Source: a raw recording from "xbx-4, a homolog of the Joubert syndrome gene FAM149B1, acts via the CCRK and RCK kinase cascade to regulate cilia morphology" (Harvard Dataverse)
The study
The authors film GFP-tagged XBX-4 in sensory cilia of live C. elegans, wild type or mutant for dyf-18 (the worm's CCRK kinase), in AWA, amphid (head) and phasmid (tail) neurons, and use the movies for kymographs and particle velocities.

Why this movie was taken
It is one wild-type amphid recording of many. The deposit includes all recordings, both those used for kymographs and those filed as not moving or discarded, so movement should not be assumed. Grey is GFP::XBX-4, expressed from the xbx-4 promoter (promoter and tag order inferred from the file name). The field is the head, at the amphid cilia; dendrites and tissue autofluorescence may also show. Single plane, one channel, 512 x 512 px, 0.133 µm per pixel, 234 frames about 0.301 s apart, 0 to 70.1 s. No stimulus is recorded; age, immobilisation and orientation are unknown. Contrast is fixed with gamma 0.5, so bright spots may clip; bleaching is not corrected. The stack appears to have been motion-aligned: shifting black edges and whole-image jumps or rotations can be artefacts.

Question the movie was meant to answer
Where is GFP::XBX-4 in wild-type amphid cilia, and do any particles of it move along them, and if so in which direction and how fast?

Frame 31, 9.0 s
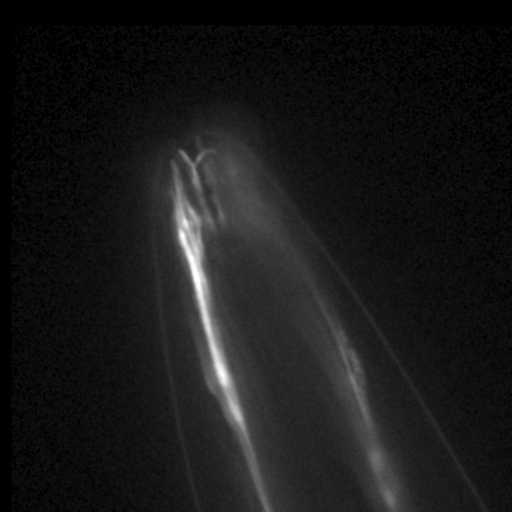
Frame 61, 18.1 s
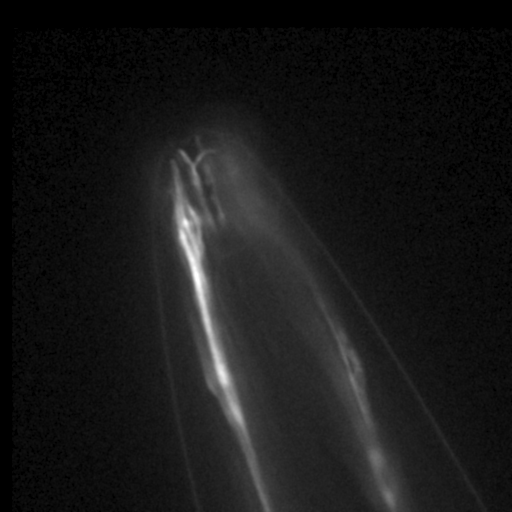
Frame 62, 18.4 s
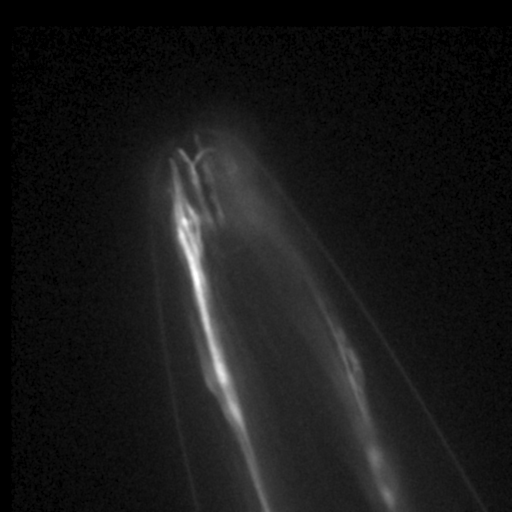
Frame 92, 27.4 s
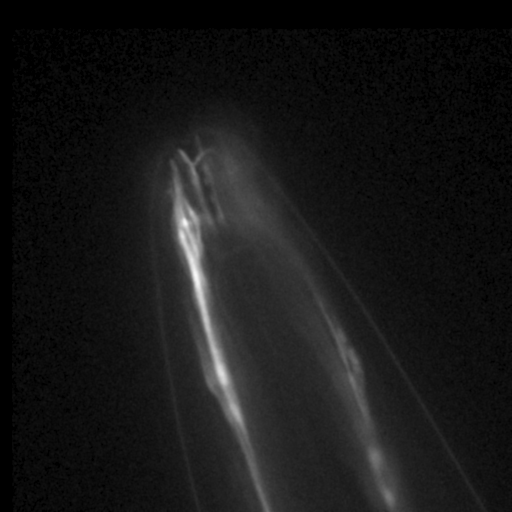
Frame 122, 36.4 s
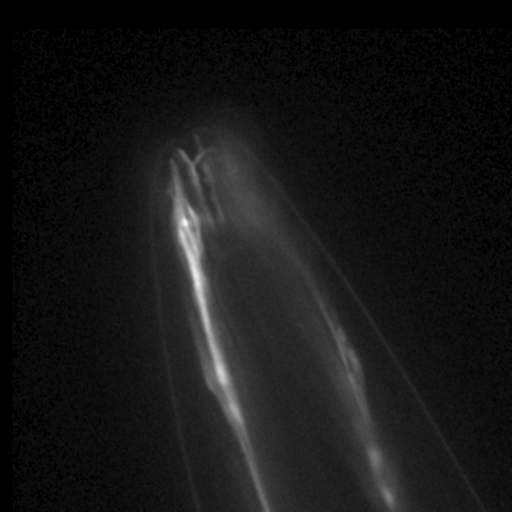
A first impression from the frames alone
XBX-4 packets climb one strand, start slowly beside the front spot, then speed up. The frame-by-frame notes record about ten faint anterograde packets. They move at about 0.3-0.4 µm/s next to the spot and 0.5-0.6 µm/s midway, and the clearest runs from about 46 to 56 s. The contact sheets are too coarse to show them independently. A slow start followed by acceleration is known for IFT motors entering other C. elegans cilia. The inference is that XBX-4 is loaded onto IFT trains near the spot and carried by kinesin-II, then jointly with OSM-3. The background does not say whether XBX-4 is IFT cargo, so speed and place of loading matter. Each packet adds only a few to about 10% to the local signal, which limits confidence.

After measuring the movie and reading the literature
XBX-4 creeps up one cilium strand, slowly first
In one strand of one live worm (1 of 6 movies analysed), faint pulses of the cilia protein XBX-4 move toward the nose tip at about 0.35 micrometres per second at first and about 0.5 a micrometre further on; the still faster motion seen beyond that may belong to a neighbouring cilium.

Two limits come first. No IFT or transition-zone marker exists in this dataset, so the proposed mechanism cannot be tested. And the acceleration is an average property: of 16 tracks above a reversed-direction null, 8 speed up, 5 are best fitted by constant speed and 3 slow down, and the brightest fits a constant 0.45 um/s.

The movement itself is plain. On the outermost strand, about 1 um to the side of the bright spot, faint signals of about 3-6% travel toward the nose tip in both the deposited and re-registered stack. Tipward correlation reaches 0.62 against about 0.1-0.25 in reverse, and is confined to a few pixels. The same signals are followed for 2.5 to 3 um, above 300 of 300 rolled nulls, but not beyond. About half are gaps rather than packets.

The ensemble speed is about 0.35 um/s just behind the spot level and 0.5 at 1-2 um. Bootstrapping supports this with and without the brightest track, and constant-speed synthetic tracks do not produce it. Averaged speeds then climb to 0.7-1 um/s beyond 2.5 um, but here the signal shifts sideways, and at 2.1 um the left side still moves at 0.40-0.47 while the right moves at 0.59-0.78 um/s. A neighbouring cilium could supply the fast part. Averaging across overlapping strands and single-plane projection could thus produce some of the gradient; alignment drift could not, because the border moves only about 5 px after frame 30.

Ordinary IFT is the best explanation by inference. IFT-A, IFT-B and BBSome enter phasmid cilia at about 0.4 um/s and accelerate after about 1.1 um (PMC11970479, the nearest paper opened); kinesin-II behaves similarly. XBX-4 shows a comparable slow start. The steep rise is not secured here. Loading beside the spot and motor handover are untested, and the spot is not on the strand.

None of five other movies repeats it: wild type 131 fails the bootstrap, 134 and both dyf-18 movies are dominated by jumps, and 135 shows a camera-pattern artefact under 154 px of drift. These are poor tests rather than true negatives.

The deposit states that XBX-4 movement and particle velocities were quantified, so transport as such belongs to the authors. Their paper could not be opened. What may be left is a speed profile for one strand in one animal: a new case of a known kind, of modest interest.

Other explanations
1) Neighbouring cilia: slow trains on one strand and faster ones on a strand 2-4 px to the right make a false gradient beyond about 2 um. FOR: lateral speed difference at 2.1 um and shift of the best offset to +2/+3 px; signals from the start are not followed past 3 um. AGAINST: the same signals are followed to 2.5-3 um. About 50% for the fast part; about 15% for the 0.35 to 0.5 rise. 2) Out-of-plane tilt lowers the projected speed near the base. Going from true 0.5 to seen 0.35 needs about 45 degrees of tilt (calculation); not testable in a single plane. About 15%. 3) Camera pattern moving under alignment: the main movie's border moves only about 5 px after frame 30, while a track moving at 0.35 um/s would need about 2.6 px per second; excluded. 4) Registration or filtering: raw and re-registered agree and constant-speed controls stay nearly flat; excluded as the cause of the ensemble rise. 5) Non-IFT motion: about 10%; coherent one-way signals argue against diffusion, but there is no IFT marker.

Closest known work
Nearest opened: PMC11970479 (passages read): IFT-A, IFT-B and BBSome entering phasmid cilia, about 0.4 um/s in the transition zone, then a steep rise; same slow start, but different proteins and neurons, single molecules, and a steep rise not secured here. PMC11043347 (passages read): kinesin-II, OSM-3, dynein and tubulin entry with rising speed; no XBX-4. PMC5331336 (passages read): dynein trains slow in the transition zone. PMC3555962 (abstract only): two kinesins in amphid middle segments, OSM-3 alone and faster distally. PMC13126320 and PMC9391949 (passages read): xbx-4 behaviour and kinase genetics, no transport data in the passages. PMC10281263, PMC11412320, PMC11917482 (opened): nothing on XBX-4 movement in the matched passages. PMC8692433 (source): not opened; PMC6482063: not available. Left as possibly new: only an ensemble speed profile for XBX-4 at the start of one amphid strand.

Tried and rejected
My first submission stated the rise to 0.9-1 um/s too strongly; the lateral and per-track tests in a check narrowed it. A path through the bright spot mixed static spot and tracks. A sheared-projection velocity scan was biased to high speed by frame-wide noise. Space-flipped and time-reversed nulls in a check gave identical scores, so they count as one null, not two. Inner and middle strands gave no robust tipward excess. Wild type 131 looked like a repeat but failed the bootstrap. Streaks in wild type 135 were rejected as camera pattern. Intensity steps near 3, 42, 49 and 56 s in the main movie affect much of the bundle at once and were filtered out.

